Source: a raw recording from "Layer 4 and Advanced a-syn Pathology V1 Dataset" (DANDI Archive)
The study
Alpha-synuclein preformed fibrils, which seed Lewy-like aggregates, were injected into mouse primary visual cortex (V1). Neuronal calcium was then imaged in vivo, in layer 4 at 3-6 months and, in another mouse line, at an advanced stage.

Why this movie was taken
It is one of many runs collected to follow V1 activity after injection; nobody chose it for what it shows. Live Scnn1a-Cre:GCaMP8s mouse 1998, 4 months after injection; the file does not say whether it received fibrils or was a control. Two-photon imaging of GCaMP8s, targeted mainly to layer 4 excitatory neurons; it brightens when they fire and does not label aggregates. Left: fluorescence, fixed contrast. Right: same field, dF/F above each pixel's 30th percentile in this clip, 0% (black) to +66% (white); fine speckle is noise, embossed edges are tissue motion. The run is labelled DG, read as drifting gratings; stimulus times are not stored. Clip 0-59.6 s, 150 frames, 0.4 s apart, each averaging four raw 10 Hz frames, so fast events are blurred. Excerpt of raw frames 888-1487 of 1500; rigidly aligned, smoothed, bleaching uncorrected. Scale not recorded; orientation may be rotated or mirrored.

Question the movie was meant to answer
Which parts of the field, if any, change in fluorescence during the run, when, and are any changes isolated or shared across the field?

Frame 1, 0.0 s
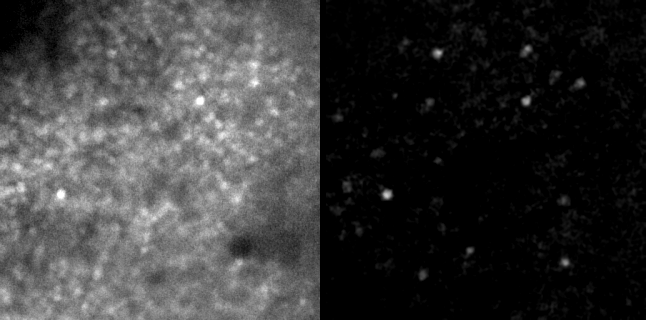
The tissue is layer 4 of mouse visual cortex, where densely packed excitatory neurons receive visual input from the thalamus and pass it to other cortical layers. Each spike opens voltage-gated calcium channels. The incoming calcium binds GCaMP8s and brightens it, and the signal fades over hundreds of milliseconds as calcium is pumped out or buffered, so brightness is an indirect, smoothed report of firing. In healthy mouse V1, drifting gratings drive neurons selectively for orientation and direction, so a given stimulus usually recruits only part of the population. The run can show whether activity here stays scattered or becomes shared. It cannot by itself show a synuclein effect, since this animal's treatment is unknown and aggregates are unlabelled.

As the clip opens, mid-run, activity is sparse. About a dozen separate, compact spots, probably cell bodies, stand above their own baselines, while most of the crowded fluorescent tissue between them does not. The two brightest cells in the raw image are also raised in dF/F, so they are probably firing or have just fired, rather than simply expressing more indicator. The unlabelled dark patches, one rounded, are probably blood vessels or their shadows. With no stimulus times, I cannot say whether a grating is driving these cells.

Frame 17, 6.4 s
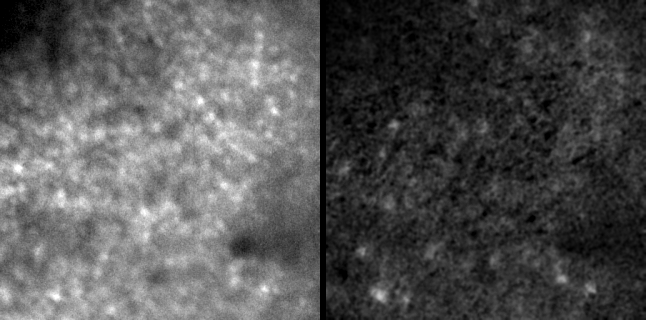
Layer 4 activity passes between small groups of cells, and a weaker, field-wide rise accompanies the largest of them. Of the two brightest starting cells, one falls to about half by 1.6 s and lingers weakly until about 4.4 s, longer than GCaMP8s decay alone would give, so it was probably still firing at a falling rate. The other barely fades and is still raised at 5.6 s, which probably needs continued spiking. From 2.0 s a cluster of different cells brightens in one part of the field and is at its strongest near 3.2 s. From 3.6 s another cell, far from it, rises sharply and stays raised for about two seconds. Background between cells also rises from 2.0 to 4.4 s and is gone by 4.8 s, perhaps shared neuropil input, since axons and dendrites fill that space.

The background is raised again from 5.6 s. At 6.4 s it is higher still, but the tissue image is blurred and dF/F is streaked, so the animal probably moved. Movement-linked arousal can raise V1 activity, but tissue displacement could produce this rise too. A few spots remain compact, mostly in the lower field; their firing is uncertain in this frame.

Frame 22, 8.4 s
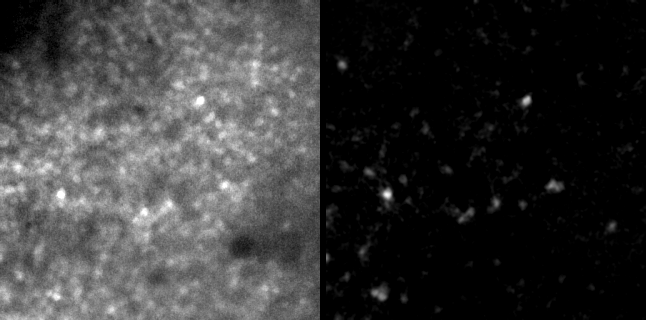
Layer 4 firing moves through a partly overlapping series of small, scattered groups, while a field-wide component rises and falls separately. Once the tissue sharpens at 6.8 s, about a dozen compact cells stand out, and about half of them change places over the next 0.8 s while the rest persist. Two lower-field cells fade, others appear by 7.2-7.6 s, and one right-hand cell is joined by its immediate neighbour at 7.6 s. That right-hand cell and a lower-left pair stay raised through 8.4 s, probably through continued firing. By 8.4 s, two well-separated cells that began rising at 8.0 s dominate in both raw image and dF/F. Such partial turnover fits selectively tuned neurons responding to changing input, but spontaneous activity could look the same.

The background persists after the blur clears, so blur alone does not explain it. It wanes by 7.6 s, returns at 8.0 s and nearly vanishes by 8.4 s. That last drop, about 13% in 0.4 s, is the same in dim and bright tissue and leaves the tissue's fine structure unchanged. A change in overall brightness or a neuropil signal shared by the whole field would fit; a focal shift fits less well.

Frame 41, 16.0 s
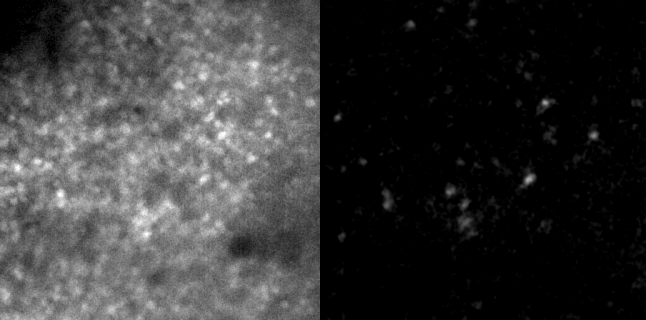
Layer 4 goes through a near-silent moment and then a shared rise, on which a few cells fire much more strongly. By 9.6 s almost every cell is near baseline, with only faint remnants of the 8.4 s pair. At 10.8 s the whole field is raised, and two widely separated cells, upper right and lower right, brighten in both raw image and dF/F, so they are probably firing. Both have largely faded by 12.0 s, while the background thins to patches.

A different upper-right cell, faint at 12.4 s, brightens at 13.2 s, stays near its peak until 14.4 s and is still raised at 16.0 s. Two others further right follow, one from 14.0 s and the other by 14.8 s; by 16.0 s only the earlier of these two is still clearly raised. A mid-right cell stays raised from 13.2 to 16.0 s, suggesting sustained or repeated firing.

The 10.8 s tissue is sharp, so blur does not explain the shared rise; neuropil input, a small focal shift or a brightness change still could. The recurring rises could follow gratings or arousal, but their timing cannot be tested here.

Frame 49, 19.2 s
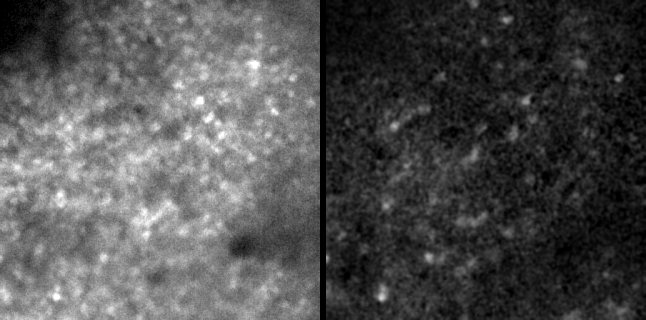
Layer 4 firing hands over from a mid-right cell and a lower-central cluster to cells in the lower left, then to a more scattered set. The mid-right cell, probably the one raised since 13.2 s, peaks at 16.4 s and fades over about two seconds, consistent with firing that tapers off rather than stops abruptly. The lower-central cluster stays raised through 18.0 s and weakens by 18.8 s. Its patchy, diffuse signal could combine several cell bodies with local neuropil. Three lower-left sites become prominent by 17.2 s. Two fade by 18.8 s, but the lowest remains bright in raw fluorescence and dF/F at 19.2 s, suggesting repeated or continued firing.

The shared background jumps within 0.4 s at 16.4 s, collapses below baseline at 16.8 s, partly returns at 17.2 s and is highest at 19.2 s, while individual cells follow slower time courses of their own. At 19.2 s several raised features are elongated along a similar slant; processes or neighbouring cells could produce this, but so could a small tissue shift, leaving a neural origin for the shared rise uncertain.

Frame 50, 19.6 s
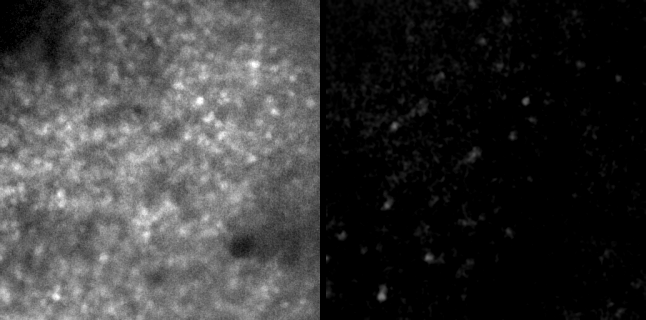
Layer 4 loses its shared rise within 0.4 s, while many of the same cells stay above their baselines. The lowest-left cell, its lower-field neighbour and a cell right of centre remain compact in dF/F, and the lowest-left cell is still bright in the raw image. They dim too, but since the background around them falls as well, this need not mean that they fired less. Their persistence fits continued firing or calcium still clearing. A small far-left cell dims by about as much as the tissue around it, so its own firing has probably changed little.

The background falls to or below baseline over most of the right and lower field, leaving a faint remnant in the upper left. Dim and bright tissue lose a similar fraction, about 11-13%, and the tissue's fine structure does not change across the drop. That favours a change in overall brightness or a fast-decaying neuropil signal shared across the field over a focal shift. Two of the slanted features break up; a central one stays elongated, so it may be real processes or adjoining cells.

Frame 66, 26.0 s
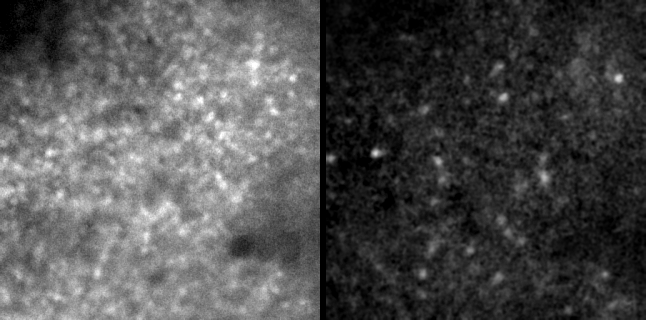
Layer 4 passes from brief firing in individual cells to a larger scattered group around one persistently active cell. The lowest-left cell fades by 22.8 s. An upper-right cell that is bright even at baseline flares at 20.8 s and is nearly back by 21.6 s, as a short burst would look. A central cell is raised in every frame from 20.8 to 26.0 s, too long for decay after one burst, so it probably keeps firing or fires repeatedly.

At 24.4 s two left-hand cells and an upper-central cell flare within 0.4 s while the whole field brightens by about 9%. By 24.8 s that shared rise has gone, yet about ten compact, separated cells stay raised against a dark background. The shared component therefore accompanies the group's onset but ends much sooner than the cells' own signals. Common input could recruit them, but coincidence is possible. By 26.0 s several of them have weakened, a far-right cell has brightened, and a short chain of sites has appeared in the lower centre.

The field-wide rise at 26.0 s is uneven, with areas around the left-hand cell still dark. A uniform brightness change alone therefore fits poorly; neuropil activity or a focal shift remains possible.

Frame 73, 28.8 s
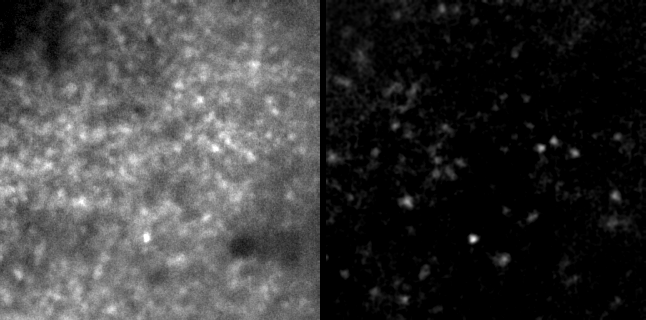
Layer 4 activity moves from a short-lived row in the lower centre to other small groups, and one lower-central cell then keeps firing as the shared rise collapses. The row stays raised through 26.8 s even as the background thins, then is largely gone by 27.2 s while the background returns. It therefore follows its own time course, as neighbouring cells or a labelled process would.

At 27.2 s an adjacent left-hand pair, a cell between them and the centre, and a far-right cell flare. The background then builds to about 18% above baseline at 28.0 s, the strongest shared rise so far and present in every part of the field, as a mid-right cell and a lower-left cell dominate. The mid-right cell dims by 28.4 s as two close neighbours brighten, perhaps through shared local input. The lower-central cell, rising at 28.0 s, stays bright in raw fluorescence and dF/F through 28.8 s, which probably needs continued spiking.

The background falls to baseline within 0.8 s, leaving an upper-left remnant. Several compact spots lie within it, so part of it is probably local cell activity; regional neuropil activity or a slight focal change could supply the rest.

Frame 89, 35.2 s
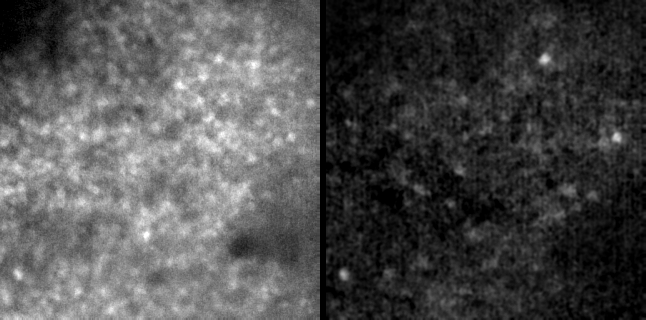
Layer 4 first settles into sparse firing, then recruits new cells as the shared rise returns and the animal probably moves. The trio right of centre is largely gone by 30.0 s. In the lower centre two immediate neighbours are active in turn. The cell that began at 28.0 s stays raised until 30.8 s, about three seconds, and as it fades the cell just above it comes up by 31.6 s and holds until about 34.0 s. Each probably kept firing or fired repeatedly. Adjacent cells with different tuning could hand over like this.

A small upper-left group changes in the same way against a mostly dark field: one cell leads at 30.0-31.6 s and its neighbour at 32.0-33.2 s.

The lower-left cell, rising at 33.2 s, peaks at 34.0 s as central cells flare, and is weaker at 35.2 s, when an upper-right and a far-right cell take over in both raw and dF/F. Between 34.4 and 35.2 s the tissue blurs, and the field-wide signal falls below baseline at 34.8 s and jumps by about 17% of baseline within the next 0.4 s. The animal therefore probably moved, and movement in awake mice can shift the focal plane by several microns (PMC7318612). The shared rise at 35.2 s could come largely from that, alongside possible neuropil activity.

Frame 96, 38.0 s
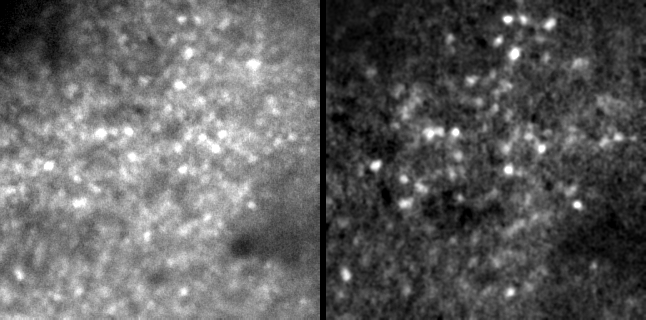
Layer 4 goes from handing activity between small groups to building up the largest co-active group so far. The upper-right cell peaks at 35.6-36.0 s and fades over the next two seconds. One cell at the top is up by 36.0 s and a cell below it by 36.4 s; at 36.8 s the top cell's immediate neighbour and a central-left cell are raised too. These stay bright as others join: a mid-right cell by 37.2 s, one right of centre by 37.6 s, then a far-left cell and several left-of-centre neighbours. By 38.0 s about twenty-five compact cells stand out in dF/F, many also in the sharp raw image.

Their onsets are spread over two seconds, which fits successive recruitment better than a single focal shift. A grating suited to these cells, recurrent excitation or arousal could drive it. Non-responding tissue between them suggests selective recruitment. The background never returns to baseline in this interval: it stays 7-13% up until 37.2 s, mainly in the upper field, then climbs to about 20% everywhere by 38.0 s as cells join, so a neuropil contribution is plausible. The lower-central tissue, however, falls below its own baseline at 36.4 s while the field around it is raised, so a focal change after the earlier movement probably contributes.

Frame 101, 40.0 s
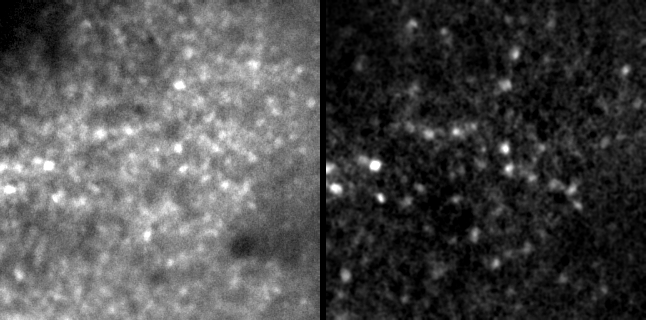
Layer 4's large co-active group breaks up cell by cell as newly active cells replace part of it. The top pair has nearly gone by 39.2 s, about as fast as GCaMP8s would fade if firing stopped near 38.4 s. The cell below them and the mid-right cell decline more slowly, so their firing probably tapered. The far-left cell stays bright throughout, which likely needs continued spiking. A left-edge cell and one right of centre flare together at 38.8 s and persist to 40.0 s, when another small left-hand cell joins. Such staggered endings and replacements suit cells with different tuning or input better than one population-wide event switching off.

The shared rise peaks at 38.4 s, about 26% above baseline, after many cells were already active, and is strongest in the upper right. It falls to a little over half of that by 39.2 s, recovers slightly at 39.6 s and drops to about 10% by 40.0 s while several cells stay bright. Decay over more than a second, alongside the dispersing group, keeps neuropil activity plausible, but movement, focus or brightness could still add to it.

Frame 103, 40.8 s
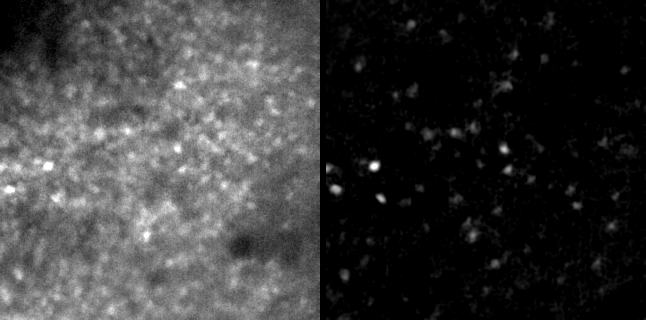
Layer 4 winds down to a few persistently active cells as the remaining shared rise drains away, with no clear new recruitment. The far-left cell, raised since 38.0 s, is still the brightest in raw fluorescence and dF/F. That is nearly three seconds, so it probably keeps spiking. The left-edge cell, the small left-hand cell and one right of centre dim but stay compact, through weaker firing or calcium still clearing. The left-of-centre row and the upper- and far-right cells fade further, although part of every cell's dimming comes from the falling background.

That background drops most by 40.4 s and is at or below baseline almost everywhere by 40.8 s. A large first step and a smaller second one would fit calcium clearing from neuropil after shared input ends. The same cells and vessel shadow remain in view, so a large focal shift is unlikely, but a slight one or a brightness change is not excluded. Faint, ragged patches at lower right are too weak to call firing.

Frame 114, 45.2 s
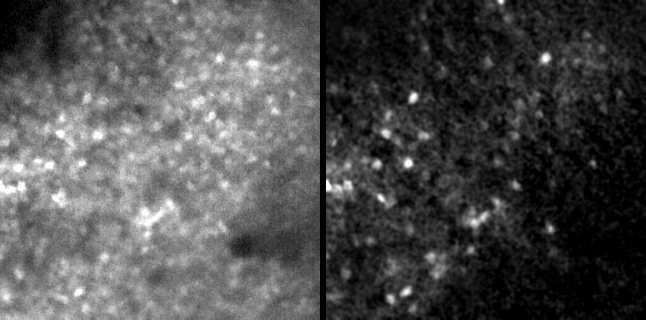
Layer 4 falls nearly quiet, then recruits a new, mainly left-sided group within 0.8 s. The far-left cell stays bright through 42.4 s and then declines, faint by 44.4 s. Raised for about five seconds in all, it probably kept spiking at a falling rate. A left-edge cell brightens again at 43.2 s while most others remain weak.

By 45.2 s a left-edge row, the far-left cell's right-hand neighbour, several cells above it and a lower-left pair are raised, with isolated cells at the top and upper right. Many also brighten in the raw image, so shared input probably made them fire together. Their background rises too, but the lower right stays dark, which argues against a uniform brightness change and fits regional neuropil activity or focal tilt.

A branched lower-central feature emerges by 42.4 s, lingers weakly and strengthens at 45.2 s. Its slanted shape suggests labelled processes or adjoining cells, although a slight focal shift could have brought it into view.

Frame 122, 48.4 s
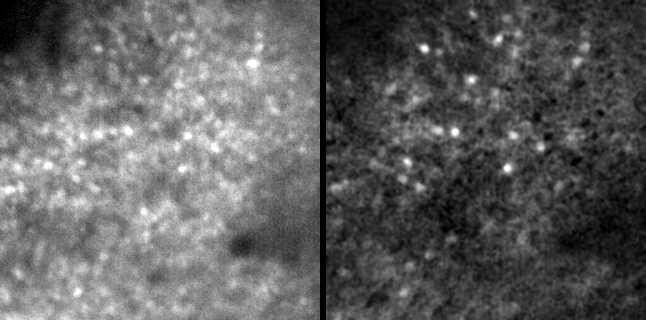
Layer 4's left-sided group breaks up around a persistent core, and firing then spreads to new cells nearer the centre and top. By 46.4 s the left-edge row and most other members are near baseline. The far-left cell's right-hand neighbour stays raised through 48.4 s, over three seconds, and a cell just below it, emerging at 45.6 s, persists more weakly; both probably keep spiking. One lower-left cell holds until 47.2 s, then fades.

At 46.8 s an upper-central cell and one right of centre flare within 0.4 s. The first weakens by 47.6 s but then holds steady; the second stays bright until about 48.0 s. An upper-right cell joins at 47.6 s. A neighbour below the cell right of centre, moderately raised since 46.8 s, brightens sharply at 48.4 s as a central cell and several upper cells appear, consistent with a fresh volley of input.

The branched feature fades and does not return with the background at 46.8 or 48.4 s, so shared brightness alone cannot account for it; its own calcium transient ending, or a focal change, could. The 48.4 s rise is strongest in the upper field, but slight blur and dark pits in dF/F suggest that tissue movement contributes.

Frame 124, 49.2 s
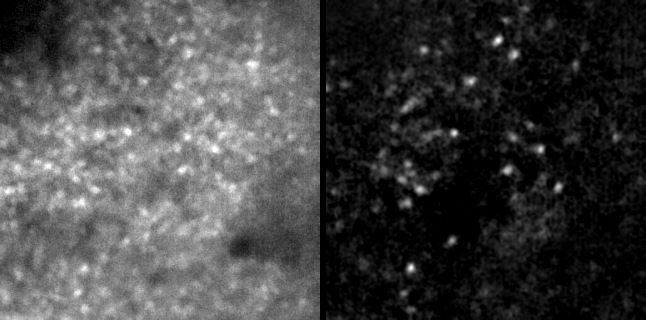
Layer 4 keeps recruiting cells while the shared rise drains away, so the 48.4 s volley is staggered rather than a single synchronous event. At 48.8 s a cell right of centre and a top cell brighten further, and two lower-field cells and one in the lower left emerge. By 49.2 s the top cell's lower neighbour and a mid-right cell, both faint before, stand out. These rises run against a falling background, and several also show in the raw image, so new spiking is likely. Meanwhile the upper-left cell fades markedly and the central cell and the one below right of centre dim, as they would if their firing had slowed or stopped.

The background falls in two steps and the dark pits largely clear, consistent with tissue settling after movement, although decaying neuropil activity could contribute. A weak, diffuse patch lingers in the lower right-centre while the tissue beside it falls to baseline; local neuropil or a slight focal tilt could explain it.

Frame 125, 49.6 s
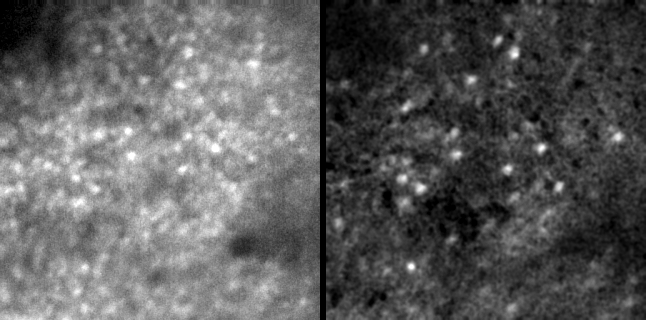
Layer 4 keeps most of its scattered active group while a few members exchange places and the shared rise returns within 0.4 s. A cell just below the central one appears, and the far-right cell, faint before, brightens; both also stand out in the raw image, so they have probably just fired. The lower member of the top pair strengthens as its upper partner weakens. The central cell and the upper of the two lower-field cells dim even though the background around them rises, so their firing has probably slowed or stopped. Three cells right of centre persist, through continued spiking or calcium still clearing.

The background rise is uneven: the lower right-centre patch strengthens, while tissue left of it and around the vessel shadow stays dark. Regional neuropil activity could produce this, but the dark pits beside cells return with the rise, so a small tissue shift or focal change probably contributes. The 49.2 s decline was therefore only a brief dip.

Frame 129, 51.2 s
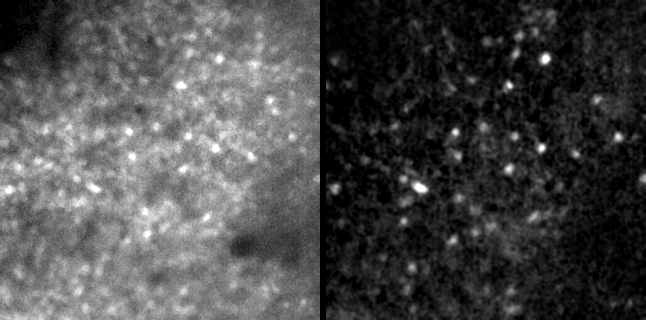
Layer 4 exchanges members of its active group and keeps it as large as before while the shared rise drains only partly, so cell recruitment and the background again follow separate courses. The rise falls from about 18% to 12% at 50.0 s and then levels off near 9-10% through 51.2 s. Two upper-left cells weaken sharply as it falls, and the mid-right cell that appeared at 49.2 s fades steadily.

New firing adds to the group. An upper cell brightens at 49.6-50.0 s, and an upper-right neighbour flares at 50.4 s and stays bright. Another mid-right cell flares at 50.4 s, and a left-edge cell follows by 51.2 s. Most of these also show in the sharp raw image, so new spiking is likely. One left-hand site keeps strengthening and becomes elongated, perhaps because an adjoining cell joins in. By 50.4-50.8 s about twenty-five cells are raised together. Two cells right of centre persist with only slight dimming by 51.2 s, probably through continued spiking.

The diffuse lower right-centre patch outlasts the first fall in background through 50.8 s, then weakens, which fits local neuropil activity, although focal tilt remains possible.

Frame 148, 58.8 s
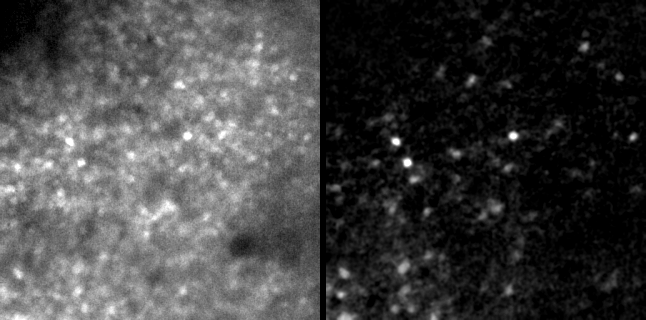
Layer 4's active group dies away and is replaced by a small new set, mainly on the left. By 52.4 s the elongated left-hand site and bright upper-right cell have dimmed sharply, and by 53.6 s few of the 51.2 s cells remain. A left-hand cell stays raised from 52.4 to 56.4 s, so it probably keeps spiking. A shared rise of about 10% from 54.8 to 56.4 s brings little strong firing.

The rise then strengthens to about 17% at 56.8 s, most in the lower left, and firing starts during it. Two neighbouring left-hand cells come up at 56.8 and 57.2 s, and a cell right of centre, quiet at 55.6-56.4 s, is active again from 56.8 s. As the background collapses over 57.6-58.0 s these cells stay bright against dark tissue, with a fainter one below the pair, so they probably keep spiking. The pair and the cell right of centre are stronger still by 58.8 s, perhaps through shared input, and several lower-left cells also strengthen.

The branched lower-central feature re-emerges by 54.8 s, is brightest with the shared rise at 56.8-57.2 s, when it gains nearly twice as much as the field, and is still raised at 58.0 s after the background has gone. A calcium transient of its own would fit, though a slight focal shift remains possible.

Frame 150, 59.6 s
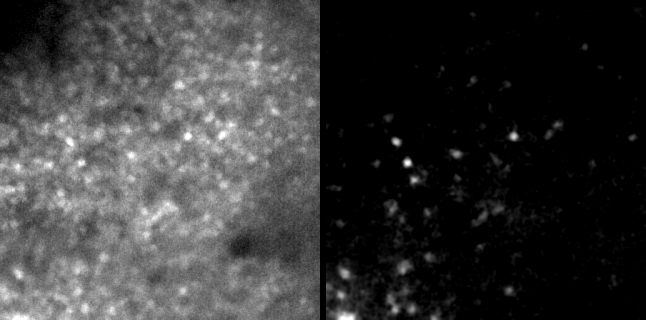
Layer 4 ends the clip with firing waning in most of the active set and persisting mainly on the left. The left-hand pair and the cell right of centre dim gradually but stay compact, as calcium clearing or a falling firing rate would look. The upper and far-right cells fade much further. The fainter cell below the pair and a central-left cell hold or slightly strengthen as the tissue around them darkens, so they probably still spike. A site at the lower-left edge brightens by 59.6 s, with a diffuse local haze, perhaps neuropil or cells just out of focus.

The background falls below baseline over the upper and right tissue but not the lower left, so regional activity or focal tilt fits better than a uniform brightness change. The branched feature keeps weakening.

Across the clip, selective, shifting groups are the clearest activity; the shared rises remain ambiguous between neuropil, overall brightness and movement or focus, and neither their stimulus dependence nor any synuclein effect can be judged.

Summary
Layer 4 excitatory neurons receive thalamic visual input and pass it on within cortex. Spiking admits calcium, and GCaMP8s reports it as a smoothed rise in brightness. Here activity stayed sparse and kept changing membership. About a dozen cells were raised at 0 s. Through 35 s, of the cells raised in any frame about half were still raised 0.8 s later and a fifth after 2 s. A large group then built up cell by cell from 36.0 s to about twenty-five cells at 38.0-38.8 s and dispersed by 40.8 s. A mainly left-sided group of similar size formed at 45.2 s, another scattered group grew from 48.4 s to about twenty-five cells at 50.4-50.8 s, and a smaller left-sided set was active from 56.8 s to the end. Some cells stayed raised for three to five seconds, probably through continued or repeated spiking, while others flared briefly. A weaker field-wide rise came and went throughout, reaching about 18% at 28.0 s, 26% at 38.4 s, 20% at 48.4 s and 17% at 56.8 s, and often collapsing within 0.4-0.8 s while individual cells stayed bright.

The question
The movie answers this partly. Isolated changes are clear: compact cells brighten or stay bright against dark tissue at 0, 24.8 and 57.6-59.6 s, with different onsets and endings. Shared changes occur at two scales. Groups of cells are co-active at 36.8-38.8, 45.2 and 48.4-51.2 s, with many non-responding neighbours. A broad background also rises and falls, as in the 19.2-19.6 s drop and the raised field at 38.0 s. Its cause is not settled. The fastest drops, such as those at 8.4 and 19.6 s, dim all tissue by nearly the same fraction without changing its fine structure, which fits overall brightness or a field-wide neuropil signal better than a focal shift; V1 neuropil is known to fluctuate coherently over at least 200 µm in layer 2/3 (PMC5519560). The tissue blurs at 34.4-35.2 s, and its fine structure then differs until about 42 s and partly again at 48.4-51.6 s, so movement and focus probably contribute there. Two other runs, one from this mouse, show background fluctuations of similar size, so they are not peculiar to this run. Without stimulus times or treatment identity, neither visual drive nor a synuclein effect can be judged.

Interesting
1. The groups near 38 s and 48.4-51.2 s share members, including upper, central and right-of-centre cells: 19 of 45 cells in the first recur among 41 in the second, where about 10 would be expected by chance. The 45.2 s group shares only 4 of its 29 cells with the first, so it is a different set. A partly recurring ensemble could reflect a repeated stimulus or local connectivity. Confidence is moderate, because both recurring episodes coincide with a similar change in tissue structure, and a returning focal plane could reveal the same cells. Test: track identified cells in volumetric recordings with stimulus times and compare shuffled activity.

2. The branched lower-central feature keeps its position and shape throughout but changes in two ways. It falls about 7% below its own baseline at 36.4 and 49.2 s while the field around it is raised, which favours a focal shift. At 42.4 s, when the tissue structure is back to its early state, it rises 28% against 9% for the field, and at 56.8 s 32% against 17%, which fits a calcium transient of its own. Confidence is moderate for both. Test: add a static red structural marker and record locomotion and pupil.

3. Some neurons stay raised for seconds while neighbours flare briefly, and in the lower centre two adjacent cells are active in turn, at 28.0-30.8 and 31.6-34.0 s. Different tuning, adaptation or excitability could explain this. Persistence is fairly certain, its cause unknown. Test: use faster imaging with targeted electrophysiology, then compare fibril and control mice.

